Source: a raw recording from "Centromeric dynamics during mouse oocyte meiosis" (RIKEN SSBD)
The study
A collection of confocal time-lapses of mouse oocytes in meiosis, on SUMO, PIAS ligases, Sgo2 and PP2A at centromeres, and on centromeric cohesion.

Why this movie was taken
It is one of several recordings of oocytes expressing mNeonGreen-PIAS(dn)-Rec8f(nc)-CENP-C, a dominant-negative PIAS tethered to kinetochores through what is, by its name, a non-cleavable Rec8 fragment; a matching set uses a cleavable fragment. Left panel: fluorescence, maximum projection of 10 planes 2.6 µm apart; green is the mNeonGreen fusion, magenta is H2B-mCherry (chromosomes). Right panel: transmitted light, middle plane only. 143 frames, about 5.58 min apart, 0 to 792 min; 0.119 µm per pixel, 30 µm field. The stage at the first frame is not recorded. 33 frames are missing and black. Whole-field jumps are probably the microscope re-centring. Images are smoothed, gamma 0.8, with one fixed contrast per channel, so a weak channel may show mostly background; bleaching is uncorrected. Depth is lost in the projection. The movie was not chosen for what it shows and may be uneventful.
Question the movie was meant to answer (inferred from the record): where is the tethered fusion seen over time, and how do the chromosomes behave in an oocyte expressing it?

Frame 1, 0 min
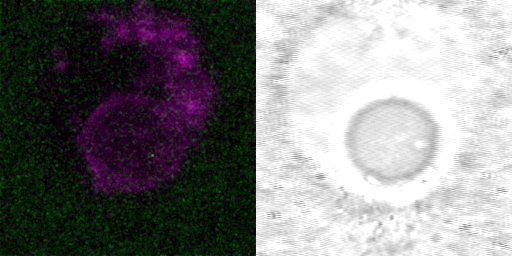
This is a mouse oocyte whose germinal vesicle (nucleus) is still intact, so it is in prophase I before breakdown. H2B-mCherry marks chromatin wrapped around a smooth sphere about 11 µm wide in transmitted light, the compact nucleolus. More chromatin spreads in diffuse clumps to one side, probably through the rest of the nucleus, whose faint outline encloses the nucleolus. This resembles the surrounded-nucleolus arrangement known from fully grown, meiotically competent oocytes. No condensed bivalents are visible.

On release from arrest, CDK1 normally drives envelope breakdown, the nucleolus disassembles, and chromatin condenses into 20 bivalents that a spindle aligns. At anaphase I, separase cleaves Rec8 on the arms so homologues part. Sgo2 and PP2A protect centromeric Rec8, holding sister chromatids together until meiosis II.

Here CENP-C should carry dominant-negative PIAS to kinetochores, where it may disturb SUMO-dependent regulation of centromeric proteins. The Rec8 linker, if non-cleavable as its name suggests, should keep the PIAS attached when separase acts. The fusion is not yet convincingly at centromeres: its channel is mostly background, with one tiny bright point by the nucleolus that could be a centromere or noise. Expression may be too low or too recent to detect.

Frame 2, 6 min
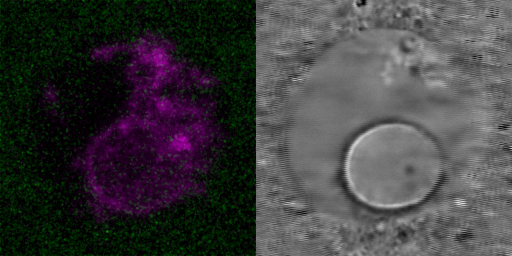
The germinal vesicle is still intact, so the oocyte has not yet begun breakdown. Transmitted light now resolves a smooth nuclear boundary about 23 µm across, separating clear nucleoplasm from granular cytoplasm, and the nucleolus inside remains round and sharp-edged. The green channel is dimmer within the nucleus than in the cytoplasm, which also fits a working barrier. That cytoplasmic signal could be autofluorescence or fusion not yet imported.

H2B-marked chromatin still partly rims the nucleolus, but much of it lies elsewhere in the nucleus, so the surrounded arrangement suggested earlier is partial at best. Several clumps look denser, including one beside the nucleolus. This may be early condensation, or heterochromatin brought into view as the nucleus shifted or focus changed; one interval cannot decide. No separate bivalents are visible.

The bright point near the nucleolus has not persisted, which weakens the centromere reading and favours noise. The fusion still has no detectable kinetochore pattern.

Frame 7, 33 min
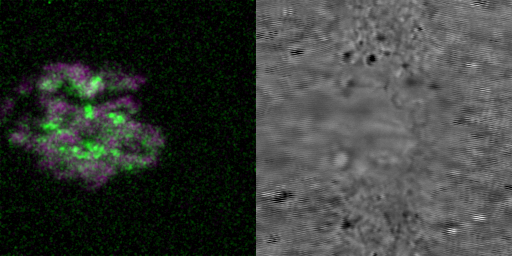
The oocyte has probably undergone germinal vesicle breakdown in the unrecorded gap before 28 min. The smooth nuclear boundary and large nucleolus are gone, leaving an ill-defined, organelle-poor zone. H2B-marked chromatin, no longer rimming a nucleolus, now forms an irregular, lumpy mass about 18 µm across. This fits condensing chromosomes gathering in early prometaphase, though individual bivalents are not resolved.

The fusion is now clearly on the chromosomes, in bright foci against a weaker haze over the chromatin. The foci are probably centromeres, as CENP-C targeting predicts; clustering and projection would explain why far fewer than 40 kinetochores are distinguishable. Breakdown may have let cytoplasmic fusion reach them, which fits the earlier dim nucleus and today's fainter cytoplasm, but rising expression or late import could also contribute. With no intermediate frames, a switch to another oocyte cannot be excluded.

From 28 to 33 min foci and chromatin rearrange without alignment. Nothing yet tests the dominant-negative PIAS effect or linker cleavage.

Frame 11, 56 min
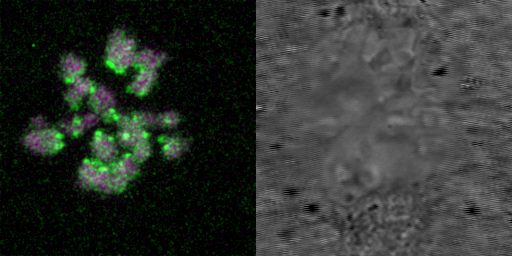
The oocyte has moved further into early prometaphase I, and its chromatin has resolved from a lumpy mass into compact, individualised chromosomes. Gaps appear in the H2B signal by 45 min and widen by 56 min. About a dozen bodies are distinguishable, fewer than 20 bivalents, probably because several touch or overlap in projection. This probably reflects condensin-driven compaction under CDK1.

The fusion's brightest foci now sit at the edges of these bodies, as expected for the end-positioned centromeres of mouse chromosomes, which strengthens the centromere reading. Many outer chromosomes have foci facing the group's centre and arms pointing outward. In other mouse oocytes, a central microtubule ball gives a similar arrangement; that may be starting here, but microtubules are unlabelled and residual centromere clustering could contribute.

Fusion haze over the arms has also risen, so targeting is not purely centromeric; Rec8- or PIAS-mediated binding is a possible cause. No metaphase plate or homologue separation is visible.

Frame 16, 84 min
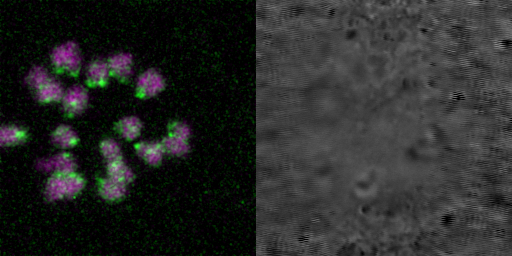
The chromosomes have spread into a prometaphase I arrangement around a chromosome-poor centre. Most of the rearrangement occurs between 61 and 73 min; afterwards the layout largely persists. About 16 to 18 rounded bodies are now distinguishable, approaching the 20 expected bivalents. Many fusion foci face the central space, with H2B-marked arms outward, which strengthens the idea of a central microtubule ball: arms are probably pushed outward while centromeres stay oriented toward microtubules. In other mouse oocytes a similar chromosome ring forms before stable kinetochore attachment.

At 78 min several bodies carry two foci on the same side. If each is one bivalent, its homologous centromeres are not yet pulled toward opposite poles. This is normal so early, so it does not reveal a PIAS defect.

The arm haze noted earlier has weakened relative to H2B by 84 min, but the foci have also dimmed. Bleaching, depth changes or reduced chromosome binding could explain this; it is not clear relocation to centromeres.

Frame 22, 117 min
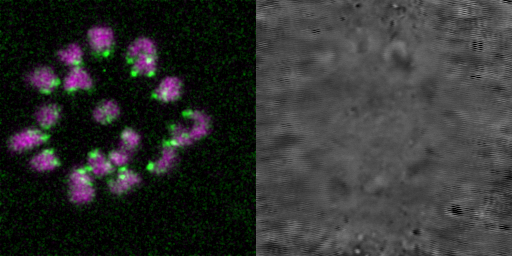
The oocyte remains in prometaphase I, with its bivalents still arranged around a chromosome-poor centre, neither aligned on a plate nor separated. Up to 106 min they mostly jostle within that layout. By 117 min, after one unrecorded time point, the file of bodies near the centre has loosened and the outline is more evenly ringed. About 18 to 20 bodies are now distinguishable, consistent with 20 bivalents. The body left in the middle probably lies above or below an unlabelled microtubule ball, flattened into the ring by projection.

The fusion is now in smaller, sharper foci at the inward-facing chromosome ends, with arm haze weaker relative to them. Because the foci regained brightness, bleaching alone no longer explains the earlier dimming; gradual centromeric enrichment is plausible, though focus could contribute. Several bodies still carry paired foci on one side, suggesting little biorientation. One elongated body has foci near opposite ends, possibly early stretching or just a neighbour's centromere. Unaligned bivalents this early do not indicate a PIAS effect.

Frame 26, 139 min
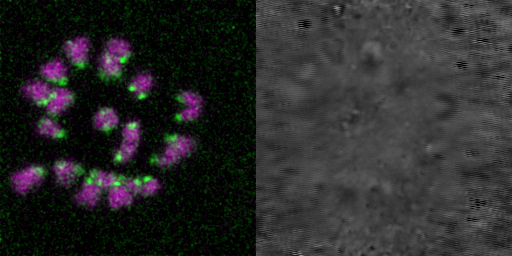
The oocyte is still in prometaphase I, but at least one bivalent now looks stretched along the axis joining its homologous centromeres. Beside the central body, two H2B-marked lobes that formed a bent chain through 128 min appear at 139 min, after one unrecorded time point, as a straight rod about 5 µm long with a fusion focus at each end. This is probably one bivalent whose centromeres are being pulled apart while arm cohesion and crossovers hold the homologues together, so those lobes may have been overcounted earlier. Microtubules are unlabelled, so chance end-to-end overlap remains possible.

Most other bivalents still ring the chromosome-poor centre with their foci inward. One hooked body opposite the rod carries both foci on its inner side, as expected without biorientation. The lower part of the ring has flattened into a crowded row, but no metaphase plate has formed. Foci remain at chromosome ends with weak arm haze. This staggered orientation is normal in prometaphase and shows no clear PIAS effect.

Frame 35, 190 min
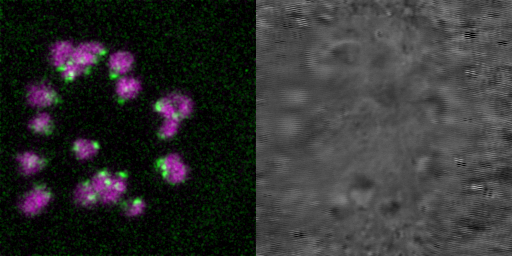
The oocyte remains in prometaphase I, roughly 2.7 to 3 h after probable germinal vesicle breakdown. Its bivalents still ring a widening chromosome-poor centre, without a plate or homologue separation. A bipolar spindle seen end-on, ringed by the "prometaphase belt" known in mouse oocytes (PMC12457643), could give this layout, but so could a persisting microtubule ball.

The stretch noted at 139 min lasts at least 17 min. The rod stays 5 to 6 µm long through 156 min, alternating between a narrow-waisted dumbbell (145 and 156 min) and a continuous rod (151 min), so it is pulled repeatedly rather than for an instant. It then bends into two lobes and moves into the ring by 178 min with foci toward its inner side; by 190 min it cannot be told apart from its neighbours. If it is one bivalent, it held opposing attachments for a while and then lost them, as is common before kinetochore fibres mature. Two touching bivalents remain possible.

The central bivalent drifts toward the crowded row after 167 min and shows foci on opposite sides by 190 min, which may mean biorientation. The hooked body keeps both foci inward until 178 min. The fusion remains at centromeric ends with weak arm haze, and nothing yet indicates a PIAS effect.

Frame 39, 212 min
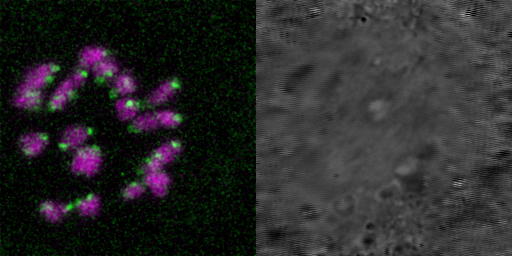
Several bivalents now appear stretched along a shared oblique axis, which suggests that a bipolar spindle is pulling homologous centromeres toward opposite poles. The ring layout largely persists at 195 min, some bodies begin lining up in rows by 201 min, and after one unrecorded time point clear rods appear at 212 min. At least two are about 5.5 µm long with fusion foci at opposite ends and continuous H2B-marked chromatin between, so arm cohesion and crossovers probably still join these homologues. Agreement among several rods makes chance overlap less likely than for the single rod at 139 min.

This axis lies roughly in the image plane, so the ring at 190 min was an end-on spindle only if the spindle has since rotated; a microtubule ball becoming bipolar is the alternative.

Other bivalents remain round or carry foci on one side, and no plate has formed, so this is still prometaphase I. The fusion remains centromeric, and this uneven progress reveals no clear PIAS effect.

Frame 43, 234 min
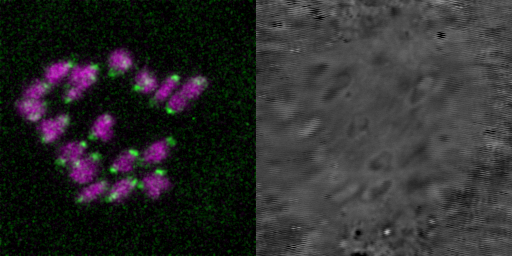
Biorientation appears to be spreading through the bivalents, still in prometaphase I. From 218 min onward more chromosomes turn so that fusion foci lie at opposite ends along the shared oblique axis noted at 212 min. By 234 min this includes several short bodies in the crowded rows on both sides of the chromosome-poor centre. A bipolar spindle near the image plane would explain such common alignment.

The bivalents remain scattered around the centre without a plate, so gaining opposite-facing centromeres seems to be preceding congression. Some still look rounded with one obvious focus, possibly because they are seen end-on or lack biorientation.

One long rod needs correcting: its additional middle focus at 223–229 min and replacement by two adjacent bodies at 234 min suggest two overlapping bivalents, not one stretched bivalent. One resulting body has foci at both ends, arguing against homologue separation. The fusion stays centromeric; no clear PIAS effect is visible.

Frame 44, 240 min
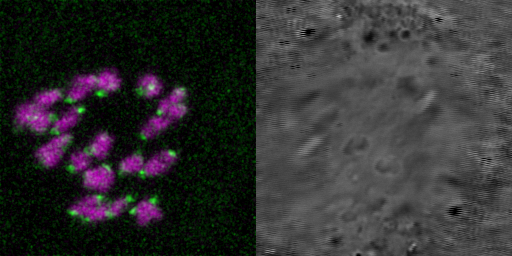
The bivalents are still being rearranged in prometaphase I, and they keep their common orientation without gathering on a plate. After allowing for a whole-field shift, the far side of the group moves inward by roughly 2 µm, while the lowest row pulls away from the bodies above it, so there is no consistent congression. The central bivalent now lies almost end to end with a shorter neighbour along the shared oblique axis, which could be mistaken for one stretched bivalent.

At least two bodies carry fusion foci at opposite ends along that axis, consistent with biorientation on a bipolar spindle. One body at the end of the lowest row keeps both foci on its inner side at both time points, so it has probably not bioriented. Another shows one focus over its chromatin and one beside it, perhaps a tilted view. The fusion remains centromeric. This mixture is compatible with normal, gradual attachment correction and does not isolate a PIAS effect.

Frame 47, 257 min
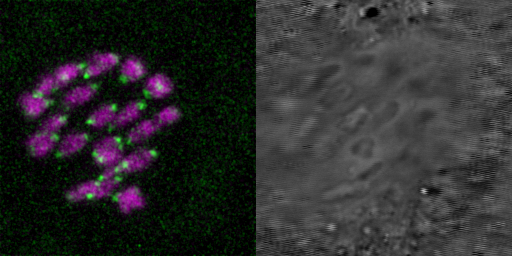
Biorientation now appears to involve much of the bivalent set, and the oocyte is still in prometaphase I. By 251 min, after one unrecorded time point, the chromosome-poor centre has largely filled with bivalents lying parallel along the oblique axis, and by 257 min several have fusion foci at opposite ends. Oblong chromosome profiles on the same axis in the single transmitted-light plane argue against a projection artefact. Peripheral bivalents have probably entered a bipolar spindle as kinetochores gained end-on attachments, although rotation of the group could also carry them across the centre.

They remain in staggered files without a plate, so orientation still runs ahead of congression. A thin chromatin bridge in the lowest row at 251 min shortens by 257 min and shows several foci, suggesting overlapping bivalents or transient stretch, not homologue separation. Two outer bodies stay rounded with one focus over the chromatin and one beside it, probably tilted or not yet bioriented. The fusion remains centromeric, and no PIAS effect can be isolated.

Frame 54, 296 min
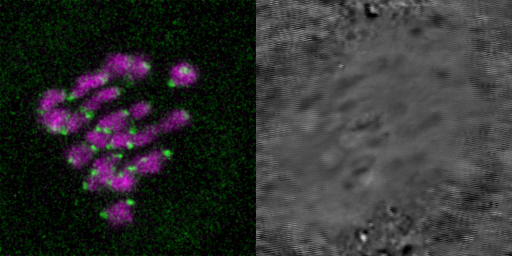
The bivalents are still being pulled both ways along what is probably a bipolar spindle, and congression is only just beginning, so the oocyte remains in prometaphase I. By 273–279 min, after an unrecorded gap, bivalents lie side by side along the oblique axis across the former centre, yet the group has lengthened along that axis, from about 16 µm at 257 min to about 22 µm. By 296 min it has shortened to about 17 µm, a broad, staggered band no tighter than at 257 min and much too deep to be a plate. Matching oblong profiles in transmitted light support this arrangement.

The lengthening comes from bivalents straying toward both presumed poles. A rounded one lies several micrometres out on one side by 273–279 min and only partly returns by 296 min; one of its fusion foci lies over the chromatin and one on the side facing the group, so it is probably not bioriented. Another lies out on the opposite side at 273–279 min, its visible focus toward the group, and is back beside its neighbours by 285–296 min. In contrast, the lowest bivalent, with one obvious focus at 279 min, carries foci on opposite sides by 296 min, suggesting newly gained biorientation.

The fusion stays centromeric. Stragglers about 4.5 h after probable breakdown could reflect slow attachment correction, but do not establish a PIAS effect.

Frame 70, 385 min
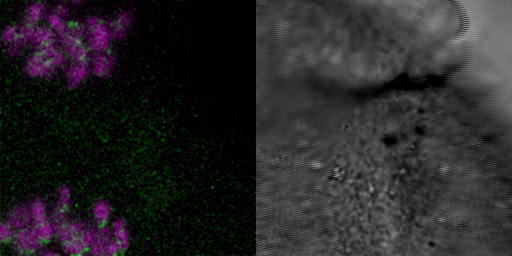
The oocyte goes through anaphase I and is extruding its first polar body. Before that, the bivalents pack into a shorter band: the stray one rejoins by 323 min, the lowest closes on the group by about 346 min, and at 374 min all lie in a single block, side by side, about 10 µm deep along their axis and 14 µm wide. This is the closest the oocyte comes to a metaphase plate; nothing is left outside, but the block is still about twice as deep as one bivalent is long. Their shared axis turns by roughly 50° between 318 and 374 min and the oocyte edge comes into view, probably as the spindle turns and moves toward the cortex. By 385 min, one unrecorded time point later, two chromosome sets lie over 20 µm apart, with a cleft between the outer set and the oocyte, so the homologues part within about 11 min.

Separase has presumably cleaved arm Rec8, freeing the homologues, so the tethered fusion did not block this step. No chromatin lags in the visible gap. Arms trail toward the midzone, and some fusion foci remain on both sets, fainter, though H2B is fainter too, so depth may contribute. Remaining foci fit a tether that survives separase, but weaker foci also remain after anaphase I in cleavable-linker recordings of this dataset, so they do not prove it. Whether sister chromatids stayed joined, the key test for PIAS and Sgo2, cannot be resolved. Anaphase from a loose plate might reflect a PIAS effect, but mouse oocytes tolerate a few misaligned bivalents (PMC3898714).

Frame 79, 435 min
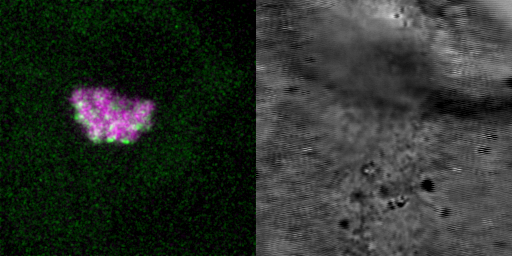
The oocyte has moved from late anaphase I into what is probably telophase I, heading toward meiosis II. By 413 min, after unrecorded frames, individual chromosomes have merged into one crescent of H2B-marked chromatin about 10 µm wide. Its concave side, facing the polar-body cleft, largely fills in by 435 min. Such clumping is usual here in mouse oocytes, which normally do not rebuild a nucleus before the second spindle forms.

Fusion foci line the side away from the cleft, where centromeres should have led toward the inner pole, so this is probably the oocyte's set; the polar-body set is presumably out of view. By 435 min some foci are brighter than at 385 min, as H2B is too, supporting depth and packing as causes of that dimming. Some fusion thus stays at centromeres after presumed separase activity. A non-cleavable linker predicts this, but weak foci are also seen on the telophase chromatin of cleavable-linker oocytes in this dataset, so incomplete cleavage or fresh recruitment could contribute.

No chromatids stray from the mass, but packing hides sister pairs, so centromeric cohesion remains untested.

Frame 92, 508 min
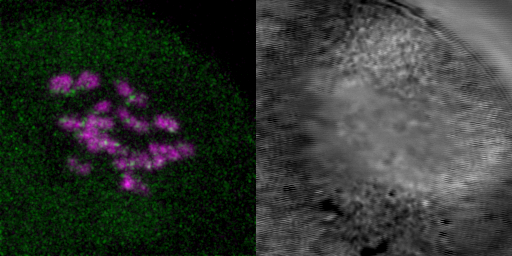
The oocyte has entered meiosis II without rebuilding a nucleus, and its chromosomes briefly line up in a row before scattering, probably in prometaphase II. The telophase mass loosens by 457 min, individual chromosomes protrude by 469 min, and at 474–480 min most form a row about 17 µm long lying across the direction of the polar body, with several outside it. The row lengthens to about 20 µm by 485 min and has broken up by 496 min. It may be a short-lived plate seen edge-on, or simply the telophase crescent spreading before chromosomes are captured. By 508 min they occupy a patch about 17 by 14 µm within an organelle-poor zone, probably the spindle region. A diffuse H2B mass at the edge at 480–485 min is probably polar-body chromatin, supporting the earlier assignment of this set to the oocyte.

Several two-lobed bodies have fusion foci between their lobes, as expected for sister chromatids joined at centromeres. Some cohesion therefore probably survived anaphase I, but neighbouring single chromatids could look similar, and bodies cannot be counted reliably. Scattering could be normal assembly, tilting, faulty attachment or partial cohesion loss.

The fusion persists as small, weaker foci; unstacking, bleaching or loss could explain the dimming.

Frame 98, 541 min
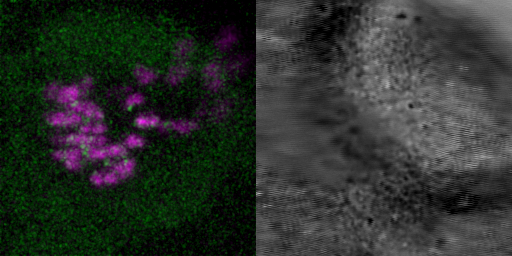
The oocyte appears to be partly congressing its meiosis II chromosomes while leaving several behind, so this is still probably prometaphase II. Most bodies, scattered at 513 min, form a dense group by 524 min, and by 535 min many lie side by side in parallel rows. Spindle capture could produce this, although a turning spindle would also compact the projected group. Several chromosomes stay outside as a loose file toward the cortex.

Within the group, some fusion foci lie between H2B lobes, compatible with joined sister centromeres. One small straggler carries a single focus at its end at 535 and 541 min, as a separated chromatid would. In the file, adjacent bodies have foci facing each other, which could be a stretched sister pair or neighbours. Partial loss of centromeric cohesion is therefore possible but unproven.

Faint H2B bodies appear near the oocyte edge, mostly between 535 and 541 min, too abruptly for likely chromosome migration. They are probably polar-body chromosomes brought into view, but dispersed oocyte chromosomes cannot be excluded.

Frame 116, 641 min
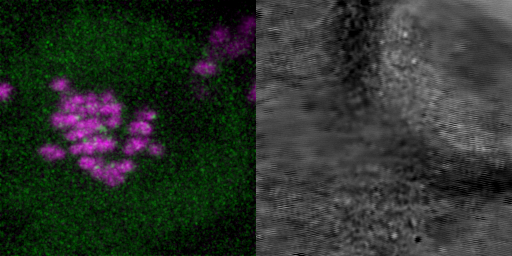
The oocyte's meiosis II chromosomes are captured but not held on a stable plate, so it probably remains in a prometaphase II-like state, over 4 h after anaphase I was first seen. The inner stragglers of 541 min appear to rejoin by 574 min, and by 625 min most chromosomes lie in parallel rows, consistent with spindle pulling. The group never flattens: it is about 8 to 10 µm deep along the presumed spindle axis at 563–613 min and about 12 µm by 636–641 min, nearly as deep as it is wide.

Chromosomes then stray in both directions: two lie toward the polar body at 608 min, one two-lobed body lies on the opposite side at 625 min, and several flank the group by 641 min. No coordinated anaphase II is visible.

Such wandering suits prematurely separated chromatids, which cannot biorient with a sister, and strengthens suspicion of centromeric cohesion loss. The two-lobed straggler could equally be an intact sister pair, so faulty attachment or light damage remains possible. Fusion foci persist, small and weak, some between H2B lobes. One outlier at 641 min has a single terminal focus, as a lone chromatid would, but this is not proof.

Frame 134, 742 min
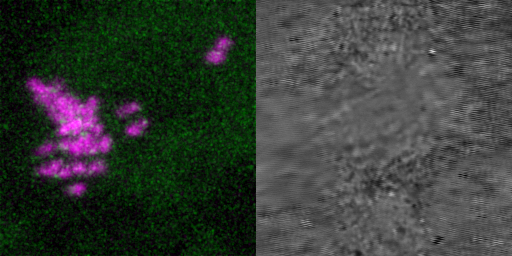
The oocyte's chromosomes scatter further, in what is probably still a prometaphase II-like state. The group is compact at 658 min, but by 669 min, after one unrecorded time point, about six chromosomes already lie outside it, on both sides along the presumed spindle axis, and strays remain on both sides at 692 min. Some drift farther toward the polar body, and by 742 min a touching pair lies about 20 µm from the main group. That pair may descend from the outer cluster seen at 708 min, although wide sampling and chromosomes entering the field prevent certain tracking. Most chromosomes stay in a dense, irregular mass, so this is not coordinated anaphase II.

Several small strays 7 to 9 µm out on the polar-body side carry a single fusion focus at the end facing away from the group, as expected for lone chromatids pulled poleward by their centromeres. This strengthens the case for premature loss of centromeric cohesion, perhaps through impaired Sgo2–PP2A protection. Intact sister pairs with faulty attachments, or a deteriorating spindle, remain possible. The weak foci show that some fusion remains tethered, but without a control the defect cannot be assigned to PIAS.

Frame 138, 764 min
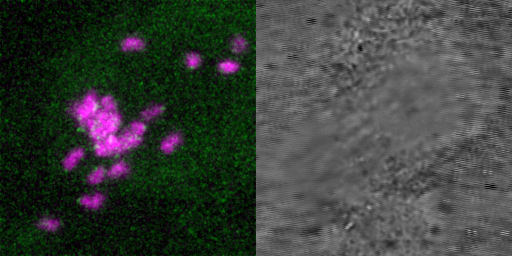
The oocyte keeps losing chromosomes from its main meiosis II group, gradually and in both directions along the oblique axis, without a coordinated anaphase II. At 747 min the group is still broad, but by 753–759 min elongated bodies sit on the side away from the polar body. By 764 min about five lie there, with several more on the other side, and the central mass has shrunk.

The strongest new evidence is orientation, and it depends on distance. Strays about 7 to 10 µm out on the polar-body side carry a fusion focus at their outer end (747, 759 min), and several on the opposite side carry theirs at that outer end (753–764 min). Lone chromatids pulled by their centromeres toward opposite poles would look like this, so premature loss of sister cohesion is now more likely. Strays farther out toward the polar body, about 12 to 20 µm away, are not being pulled outward in the same way: where a focus is clear it lies centrally or on the side facing the group (747–764 min). They have probably passed beyond a spindle pole, with centromeres still held toward it, or lost contact with the spindle. Intact sister pairs attached to one pole remain possible.

The distant touching pair has probably parted to 5–6 µm by 753 min, but lacks clear paired foci, so sisters and neighbours cannot be told apart. The weak fusion remains tethered; a PIAS-specific cause still needs the control.

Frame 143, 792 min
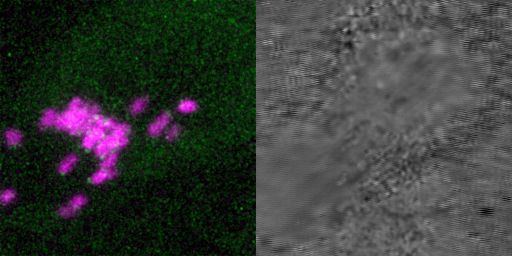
The oocyte ends the recording still in a prometaphase II-like state, its meiosis II chromosomes neither aligned nor segregated in a coordinated anaphase II. The loss noted at 764 min is not purely one-way. On the polar-body side, the body nearest the group appears to rejoin it by 786 min, and the farthest visible stray goes from about 16 µm to 11–12 µm from the group between 781 and 786 min. If these are the same chromosomes, microtubules still move them both ways, though bodies leaving the field make tracking uncertain. Strays on the opposite side persist.

Fusion foci fit this two-way traffic. Nearer strays still carry them at their outer ends: one toward the polar body through 786 min, others opposite at 786–792 min, again favouring lone chromatids and lost centromeric cohesion. At 775 min, however, two strays lying apart from the group on the polar-body side carry theirs at the end facing it, as chromosomes drawn back by their centromeres would. A two-lobed chain at 781 min has only one clear outer focus, so a stretched sister pair is unproven.

Weak fusion thus remains tethered long after anaphase I; attributing the disorder to PIAS requires the control.

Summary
This mouse oocyte began in prophase I with an intact nucleus. The nucleus probably broke down in the gap before 28 min, when the fusion first marked chromosomes. Bivalents individualised by 56 min and formed a ring with centromeres facing inward at 84–190 min, probably around a microtubule ball. From 212 min, centromeres increasingly faced opposite ends of a shared axis, probably as a bipolar spindle pulled on homologues held together by arm cohesion and crossovers. The group first lengthened to about 22 µm along that axis (279 min), with bivalents straying toward both ends, then shortened to about 12 µm by 318 min. At 374 min all bivalents lay in one loose plate about 10 µm deep, and by 385 min homologues had separated and a polar body was forming, presumably after separase cleaved arm Rec8.

The oocyte's set clumped by 413–435 min, spread into a short-lived row at 474–485 min without rebuilding a nucleus, and scattered in meiosis II by 508 min. Partial gathering at 541–658 min gave way, from 669 min, to chromosomes straying in both directions through 792 min, without coordinated anaphase II. Lone sister chromatids, unable to biorient, would behave this way, but intact pairs with faulty attachments could too.

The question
The movie answers partly. Localisation is fairly clear: the fusion is undetectable at 0–6 min, shows foci plus arm haze at 33–56 min, and concentrates at centromeric ends by 117 min. Foci persist at 385–435 min and weakly to 792 min, compatible with a non-cleavable tether. Weak foci also remain after anaphase I in two cleavable-linker recordings, so persistence alone does not show that the linker resisted separase.

Chromosome behaviour is described but not explained. Homologues separate by 385 min, so the fusion does not block anaphase I; meiosis II chromosomes fail to stay aligned (508–792 min). Single outward foci on the nearer strays (669–792 min) favour lost sister cohesion without proving it. Five to six hours after anaphase I, strays make up about 15% of the chromatin area here, against 2–5% in the two cleavable-linker oocytes examined, but two other non-cleavable oocytes also keep most chromosomes grouped (2–3%). So few recordings, with much variation between oocytes, do not let PIAS be blamed.

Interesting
1. Centromeres face opposite ends before bivalents congress (212–279 min), and anaphase I follows from a plate still about twice as deep as one bivalent (374 min). Biorientation may not require central alignment, and the checkpoint may tolerate imperfect packing. The order is fairly certain; anaphase onset fell between 374 and 385 min. Labelled microtubules, Mad2 imaging and faster sampling would test this.

2. Meiosis II strays within about 10 µm of the group mostly carry their focus at the outer end, while several farther out toward the polar body carry it on the side facing the group (747–775 min), and some then seem to move back (781–786 min). Chromatids hauled to a pole, overshooting it and being drawn back by their centromeres could do this, but uncertain tracking and faint foci make confidence moderate to low. Chromosome spreads with centromere counts would identify lone chromatids; Sgo2 and PP2A staining would test protection, and dimmer illumination would test light damage.

3. Fusion foci fall to roughly 40% of their pre-anaphase strength in meiosis II, although H2B is bright at 792 min and cytoplasmic haze exceeds the 117–240 min level. Similar falls occur with either linker in other recordings, so residual cleavage is not needed to explain it; CENP-C turnover, bleaching, depth and autofluorescence compete. Confidence is low. Photobleaching recovery, immunoblots for cleavage products and uninjected oocytes would distinguish these.

